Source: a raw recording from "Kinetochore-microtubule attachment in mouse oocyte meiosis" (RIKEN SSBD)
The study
The authors ask how attachments of chromosomes to spindle microtubules are regulated during meiosis I, examining Aurora B/C kinases, PP2A-B56 phosphatase, Cdk1 and the phosphorylation of the kinetochore protein BubR1.

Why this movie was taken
It is one of a set of oocytes expressing mEGFP-BubR1, either wild type or a mutant (the archive names 3A), collected to compare these forms. Which form this oocyte had is not recorded; the file name says "BubR1-CAD", which the record does not explain. Left panel: confocal fluorescence, maximum projection of 17 planes 1.5 µm apart; green is mEGFP-BubR1, magenta is H2B-mCherry (chromosomes). Right panel: transmitted light, middle plane only. Field 30 µm, 0.068 µm per pixel. There are 61 frames about 15 min apart, 0 to 898.6 min; the stage at the first frame is not recorded. Nineteen frames are missing and black. Whole-field jumps are probably the microscope re-centring. Images are smoothed, gamma 0.8, with one fixed contrast per channel, so a weak channel may show mostly background; bleaching is uncorrected. The projection hides depth.

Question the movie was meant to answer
How do the chromosomes and the tagged BubR1 behave over time in an oocyte expressing this form of BubR1?

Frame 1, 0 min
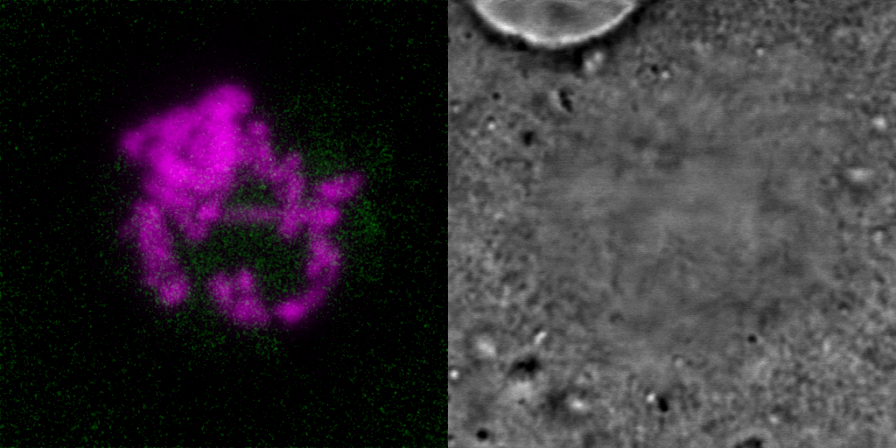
This is a mouse oocyte in meiosis I, when paired homologous chromosomes (bivalents) must attach to a spindle built without centrosomes and then separate. Early attachments are often wrong. In mouse oocytes, Aurora B/C kinases destabilise kinetochore-microtubule attachments, while PP2A-B56, recruited by phosphorylated BubR1, counters them; rising Cdk1 activity helps shift the balance toward stability. BubR1 also serves the spindle checkpoint. The experiment asks how chromosomes and tagged BubR1 behave with one form of the protein, though whether it is wild type or 3A is not recorded.

The oocyte seems to be just after germinal vesicle breakdown. Its H2B-labelled chromatin is partly condensed and forms a group about 16 µm across: a dense mass lies at one side, and thick strands, one drawn into a thin thread, curve around a chromatin-poor space about 8-10 µm wide. The mass may be chromatin that had gathered around the nucleolus. The cytoplasm there is smooth and granule-free, as expected of former nuclear territory, with no clear envelope or nucleolus in this single plane. No aligned plate has formed. mEGFP-BubR1 is faint and diffuse, slightly higher around and between the chromosomes, with no distinct kinetochore spots, so recruitment is either not yet established or too weak to detect.

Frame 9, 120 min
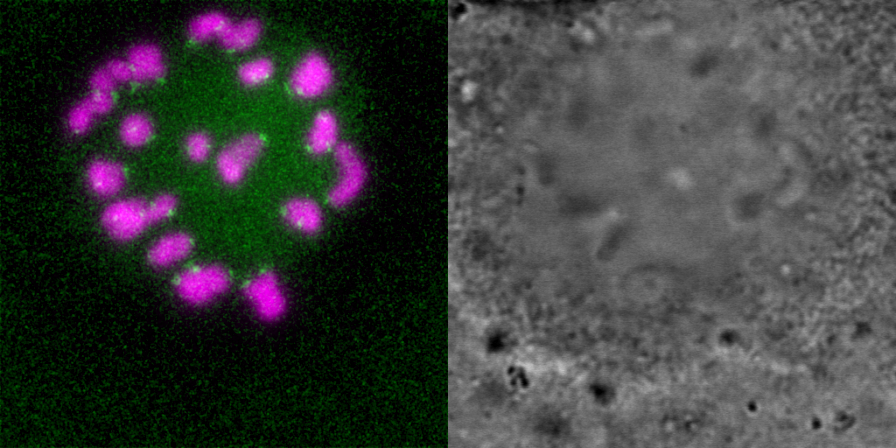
The oocyte is now in early prometaphase I. Its chromatin has compacted into separate, stubby bivalents, and these have spread around a chromosome-poor centre. The dense mass resolves quickly: it is still clumped at 15 min and largely separated by 45 min. After that the bivalents mainly shift and spread into an open shell about 20 µm across, with about 19 distinguishable bodies (mouse has 20 bivalents). In other mouse oocytes, chromosomes move to the surface of an acentrosomal microtubule ball at this stage. Two bodies appear over the centre in this projection, and they probably lie on the near or far face of the shell. Microtubules are unlabelled.

Kinetochores begin showing mEGFP-BubR1 spots by 15 min, and still carry them at 120 min, many at the inward-facing ends of bivalents. Roughly 30-40 spots are visible, so most of the 40 sister-kinetochore pairs expected on 20 bivalents seem to hold BubR1. This fits kinetochores that lack stable attachments and are pulled or oriented toward central microtubules. Diffuse BubR1 also rises inside the shell, perhaps from spindle association or enrichment in organelle-poor cytoplasm, and more weakly outside it, so continued expression may contribute. No metaphase plate has formed.

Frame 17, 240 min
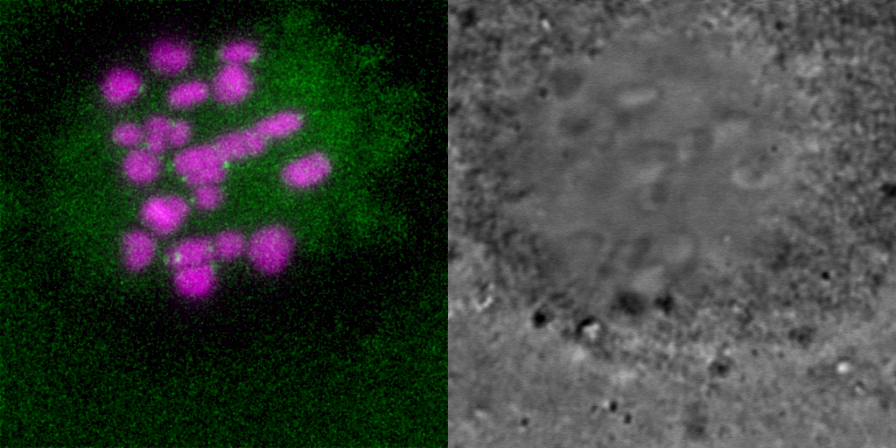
The oocyte is moving from an open chromosome shell toward a bipolar arrangement, though it has not reached metaphase. The shell is intact at 135 min. By 180 min bivalents are drawing inward, and several lie with their long axes roughly parallel and BubR1 spots at opposite ends, as expected when homologous kinetochores are being pulled toward opposite poles. By 240 min the former centre is occupied by bivalents, some overlapping in a row, and the group has narrowed from about 20 to 15 µm across.

Diffuse BubR1 now extends beyond the chromosomes on two opposite sides, spanning about 24 µm. The microtubule ball is probably elongating into a spindle, leaving the bivalents in a broad, disordered middle zone.

Kinetochore BubR1 spots are fewer and weaker by 240 min. More stable attachments could reduce BubR1 recruitment, but H2B is also dimmer, so bleaching or depth may contribute. The remaining spots show that some kinetochores still hold BubR1.

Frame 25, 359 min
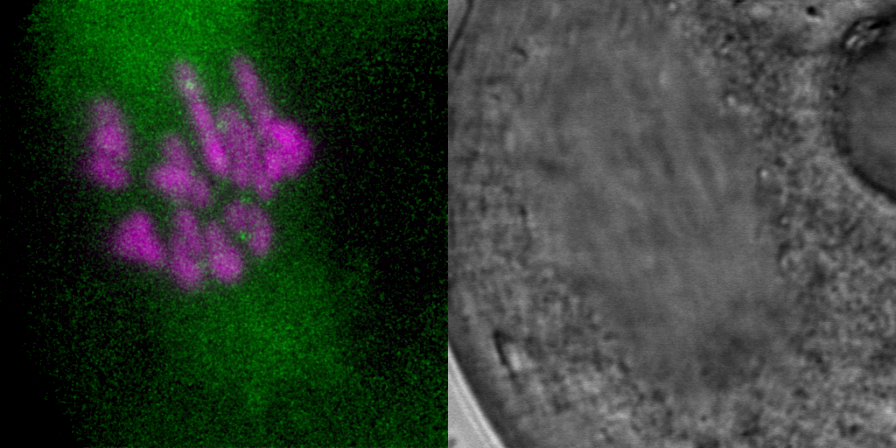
The oocyte has built a bipolar spindle, and its bivalents come under pole-to-pole tension without forming a tight plate. By 285 min most have lined up parallel along the axis, and by 300-315 min they form a band about 12 µm deep. Several then lengthen, from roughly 4 µm to perhaps 7-9 µm by 344-359 min (overlap in projection may exaggerate this), as expected when bi-oriented homologues are pulled while chiasmata still hold them. At 359 min they are spread about 15 µm along the axis, and an irregular gap begins to divide them into two uneven tiers, with long rods still on one side. This could be the start of anaphase I, or bivalents sitting at different levels on the spindle.

Fibrous striations now run along the clear zone, supporting an elongated microtubule array. Between 315 and 359 min its axis turns by roughly 60 degrees in the field, and the chromosomes come about 7-10 µm nearer to one oocyte edge, with the spindle lying side-on, nearly parallel to it. In other mouse oocytes the spindle migrates along its long axis in an actin-dependent manner (PMC4074394), so a side-on approach may instead reflect the oocyte or spindle turning. Arrival of a pole at the cortex is not seen.

Weak BubR1 spots persist at some bivalent tips, so tension has not emptied every kinetochore. Diffuse BubR1 brightens on both polar sides, which bleaching cannot explain; reduced depth could.

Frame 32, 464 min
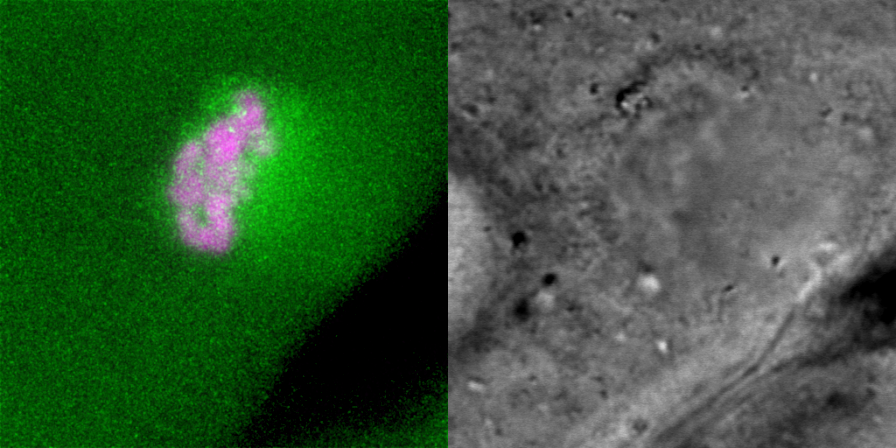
The oocyte passes through anaphase I and is now in the transition to meiosis II. Segregation itself falls between 359 and 404 min, when no frames exist. At 404 min a single C-shaped chromatin group about 10 by 8 µm sits behind a striated clear zone, and a cleft notches the cell outline where that zone meets a new boundary. This fits a late-anaphase or telophase set, with cytokinesis cutting across the central spindle; the sister set is outside the view. The long bivalents at 359 min were therefore near, or entering, segregation. By 419 min the set has compacted into one fused mass about 9 by 5 µm, and labelled cytoplasm appears beyond the cleft by 434 min, probably that of the sister product.

The mass does not form a nucleus. It opens into a rounded, hollow-looking group at 434-449 min, then a looser, lobed band about 11 µm long at 464 min, probably as a second spindle forms. In other mouse oocytes anaphase I to interkinesis takes about 40 min, and interkinesis, with partial decondensation, another 40 min (PMC6680117), so this pace looks ordinary.

Diffuse BubR1 concentrates in granule-poor cytoplasm on the side facing the cleavage plane, perhaps among central-spindle remnants and then new spindle microtubules. Cytoplasmic BubR1 also rises, through expression or better visibility. Kinetochore spots are absent at 404-449 min and a few return at 464 min, which suggests kinetochores are recruiting BubR1 again.

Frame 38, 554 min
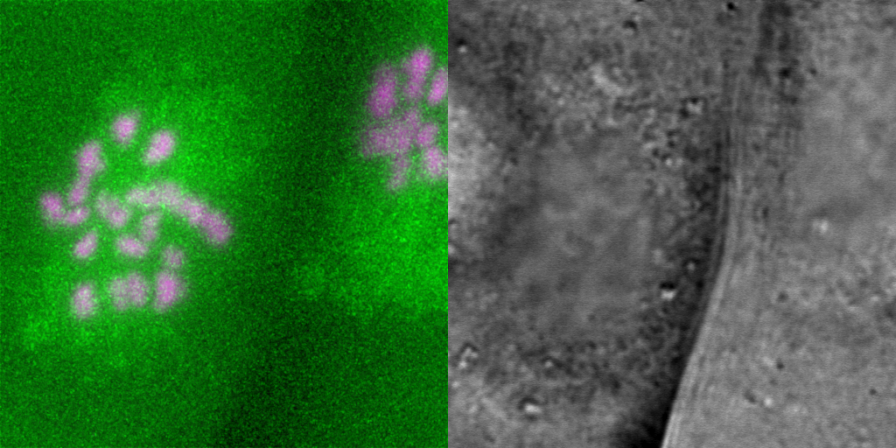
The followed chromosomes enter prometaphase II. The fused band stretches to about 15 µm at 479 min, then opens abruptly by 494 min into separate bodies. By 524 min about 17 short chromosomes are scattered over roughly 18 by 10 µm, and at 554 min they form a rounder group about 13 µm across, with several joined or overlapping. A count near 20 fits dyads, with sister chromatids still together. In other mouse oocytes chromosomes individualise and congress in prometaphase II over about 70 min (PMC6680117), so this scatter may be a normal stage on a new spindle. In projection, a broad plate turning face-on could look similar.

Kinetochores hold BubR1 again: spots are most obvious along the band at 479 min and among the separating chromosomes at 494 min, then become hard to distinguish by 524 min. Attachment may have reduced recruitment, but bleaching or the rising diffuse signal could also hide spots.

The cell across the cleft also contains condensed chromosomes, entering view from 479 min, in BubR1-rich, granule-poor cytoplasm. By 524-554 min the two cells press together along a front that crosses nearly the whole 30 µm field, with only a few micrometres between them. That leaves little room for two zonae and follows the cleft seen earlier, so the neighbour is probably the sister product of meiosis I rather than another oocyte. It looks too large for an ordinary polar body, which suggests an unusually equal division.

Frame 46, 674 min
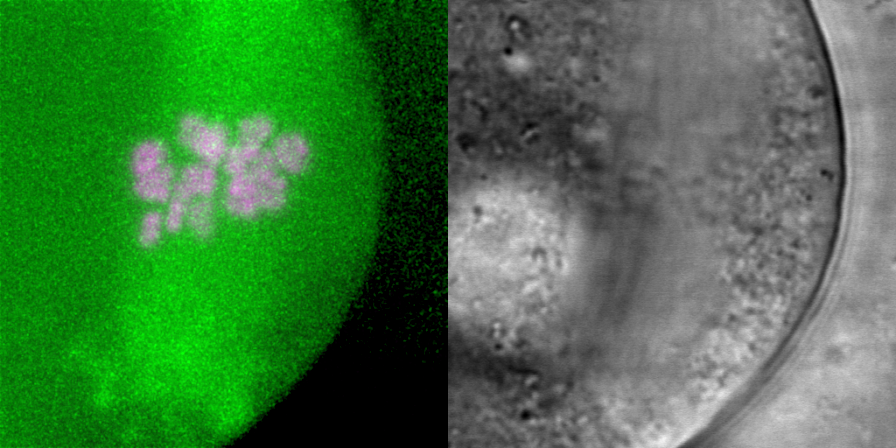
The oocyte's products remain in meiosis II, with condensed chromosomes that neither separate into two sets nor form nuclei. From 554 to 599 min, the followed set keeps a rosette about 12 µm across inside a rounded, granule-free zone. This stability weakens the idea of disordered scatter and favours a loose plate viewed roughly from a pole. The sister cell stays closely apposed, with its own condensed chromosomes and BubR1-rich zone, so both products appear to have entered the same state. In other work, oocytes that divide symmetrically in meiosis I become '2-cell-like' meiosis II oocytes (PMC4074394).

At 674 min, chromosomes form a thick band about 12 by 8-9 µm. Diffuse BubR1 and clear cytoplasm extend from both broad faces, as expected for a metaphase-II-like spindle seen from the side, lying roughly along a free cell surface. The view has moved during an hour without frames, but a large rounded body lies beside the chromosomes both before and after, so this is probably the same cell turned. Mouse eggs normally arrest here through Emi2 inhibition of APC/C (PMC1794241). BubR1 kinetochore spots are not distinguishable, consistent with attachment but possibly masked by the bright background.

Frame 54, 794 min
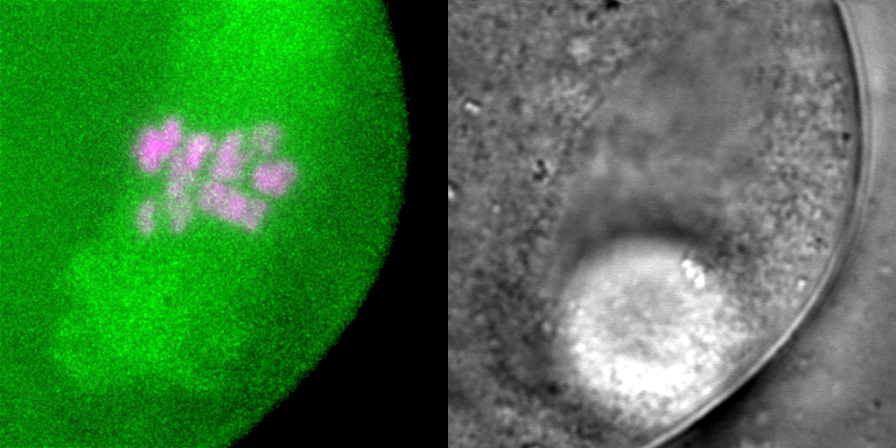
The cell remains in a metaphase-II-like state for another two hours, its chromosomes held together on one spindle without a lasting split into two sets. They tighten from the loose band at 674 min into a plate about 6 µm deep at 719-734 min, with a few stragglers off it. By 794 min they have loosened again to about 8 µm, with rod-like bodies and gaps resembling 674 min. Because this spread is reversible, it fits chromosomes shifting within the spindle or a changing viewing angle better than the onset of anaphase II.

Diffuse BubR1 persists on both faces and tilts with the plate, suggesting that the spindle turned slightly as a unit. With no kinetochore spots resolved, checkpoint activity cannot be judged, though Emi2-dependent arrest could explain the delay.

A rounded body about 11 µm wide shifts to lie beside one spindle half in transmitted light. A similar smooth body has been at the edge of view since the first frame, before any division, so it is not a polar body. It is probably an oil droplet left by microinjection, or a vacuole, carried passively beside the spindle.

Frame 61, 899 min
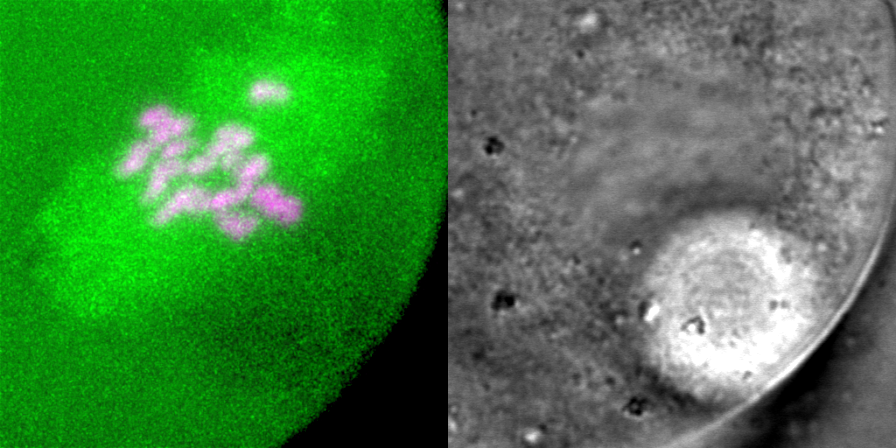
The cell ends the recording still in a metaphase-II-like state, now with one chromosome clearly off its plate. The main group first loosens into a broader rosette at 824-854 min. At 884 min one condensed body lies toward one pole, still close to its neighbours, and at 899 min it is about 4 µm centre to centre from the nearest, with a clear gap, while the others form a tilted band about 13 by 8 µm. With no matching set moving to the opposite pole, this looks like a congression or attachment error rather than anaphase II. Its H2B signal is similar to that of the other bodies and about one-seventeenth of the whole, which favours an intact dyad over a single chromatid, although overlap in projection makes this approximate.

Diffuse BubR1 and faint fibrous striations turn with the plate, supporting rotation of one coherent spindle. Even the stray chromosome shows no distinct BubR1 spot, but the bright background could hide one.

The rounded body persists beside the spindle, without chromosomes. With the BubR1 form unrecorded, the misalignment cannot be assigned to the mutation.

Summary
In meiosis I, bivalents must attach to an acentrosomal spindle, with Aurora B/C loosening and PP2A-B56 stabilising attachments; neither activity is reported here. The oocyte begins around nuclear envelope breakdown. Its clumped chromatin resolves into separate bivalents by 45 min, and these form an open shell by 120 min, with BubR1 spots at most kinetochores. From 180 to 240 min the bivalents move inward as the presumed microtubule ball elongates, and the spots weaken. By 344-359 min the bivalents are stretched along the axis of a bipolar spindle that lies side-on near one edge, without having formed a tight plate. Anaphase I falls between 359 and 404 min: at 404 min one chromatin set lies behind a clear zone and a cleavage cleft. That set compacts by 419 min, forms no nucleus, and opens into separate, dyad-like chromosomes by 494 min. A large neighbouring cell, probably the sister product, also holds condensed chromosomes. From 674 min what is probably the same followed cell holds a metaphase-II-like plate that tightens, loosens and turns. By 884-899 min one chromosome lies off it, with no lasting anaphase II.

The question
Partly. The chromosomes progress through individualisation, bipolar stretching (344-359 min), anaphase I (unrecorded, but complete or nearly so by 404 min) and a prolonged metaphase-II-like state, so this oocyte was not permanently blocked in meiosis I. Kinetochore BubR1 appears by 15 min, persists at 120-180 min, declines by 240 min and remains weakly at some bivalent tips at 359 min. It is absent at 404-449 min, returns at 464-494 min, clearest at 479 min, then is lost in diffuse signal that increases overall. The spots fit recruitment before stable attachment, but bleaching, depth and background prevent firm quantification. Segregation was unrecorded, microtubules were unlabelled and the BubR1 form is unknown, so the movie cannot show what the mutation does.

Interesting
1. Meiosis I may have divided unusually equally: a cleft is present at 404 min, and by 524-599 min two cells with condensed chromosomes press together along a front that crosses nearly the whole 30 µm field. The spindle lay parallel to the nearest edge at 359 min, so no pole may have reached the cortex before anaphase. Confidence is moderate, since neither whole cell is in view. Whole-cell imaging with a membrane label through 360-420 min would test it.

2. One chromosome lies toward a pole at 884-899 min. Its H2B content, similar to that of its neighbours, favours a dyad with faulty attachment over a single chromatid that separated early. Its displacement is fairly certain, its identity is not. Kinetochore counts with a CENP-C or centromere label, plus cold-stable microtubule staining, would distinguish them.

3. Diffuse BubR1 follows both spindle halves and turns with the plate (674-899 min). It may bind spindle components, or simply fill organelle-poor cytoplasm. Enrichment is clear, but its cause is uncertain. Free mEGFP as a control, a tubulin label and brief nocodazole treatment would separate these, with photobleaching recovery to measure binding.

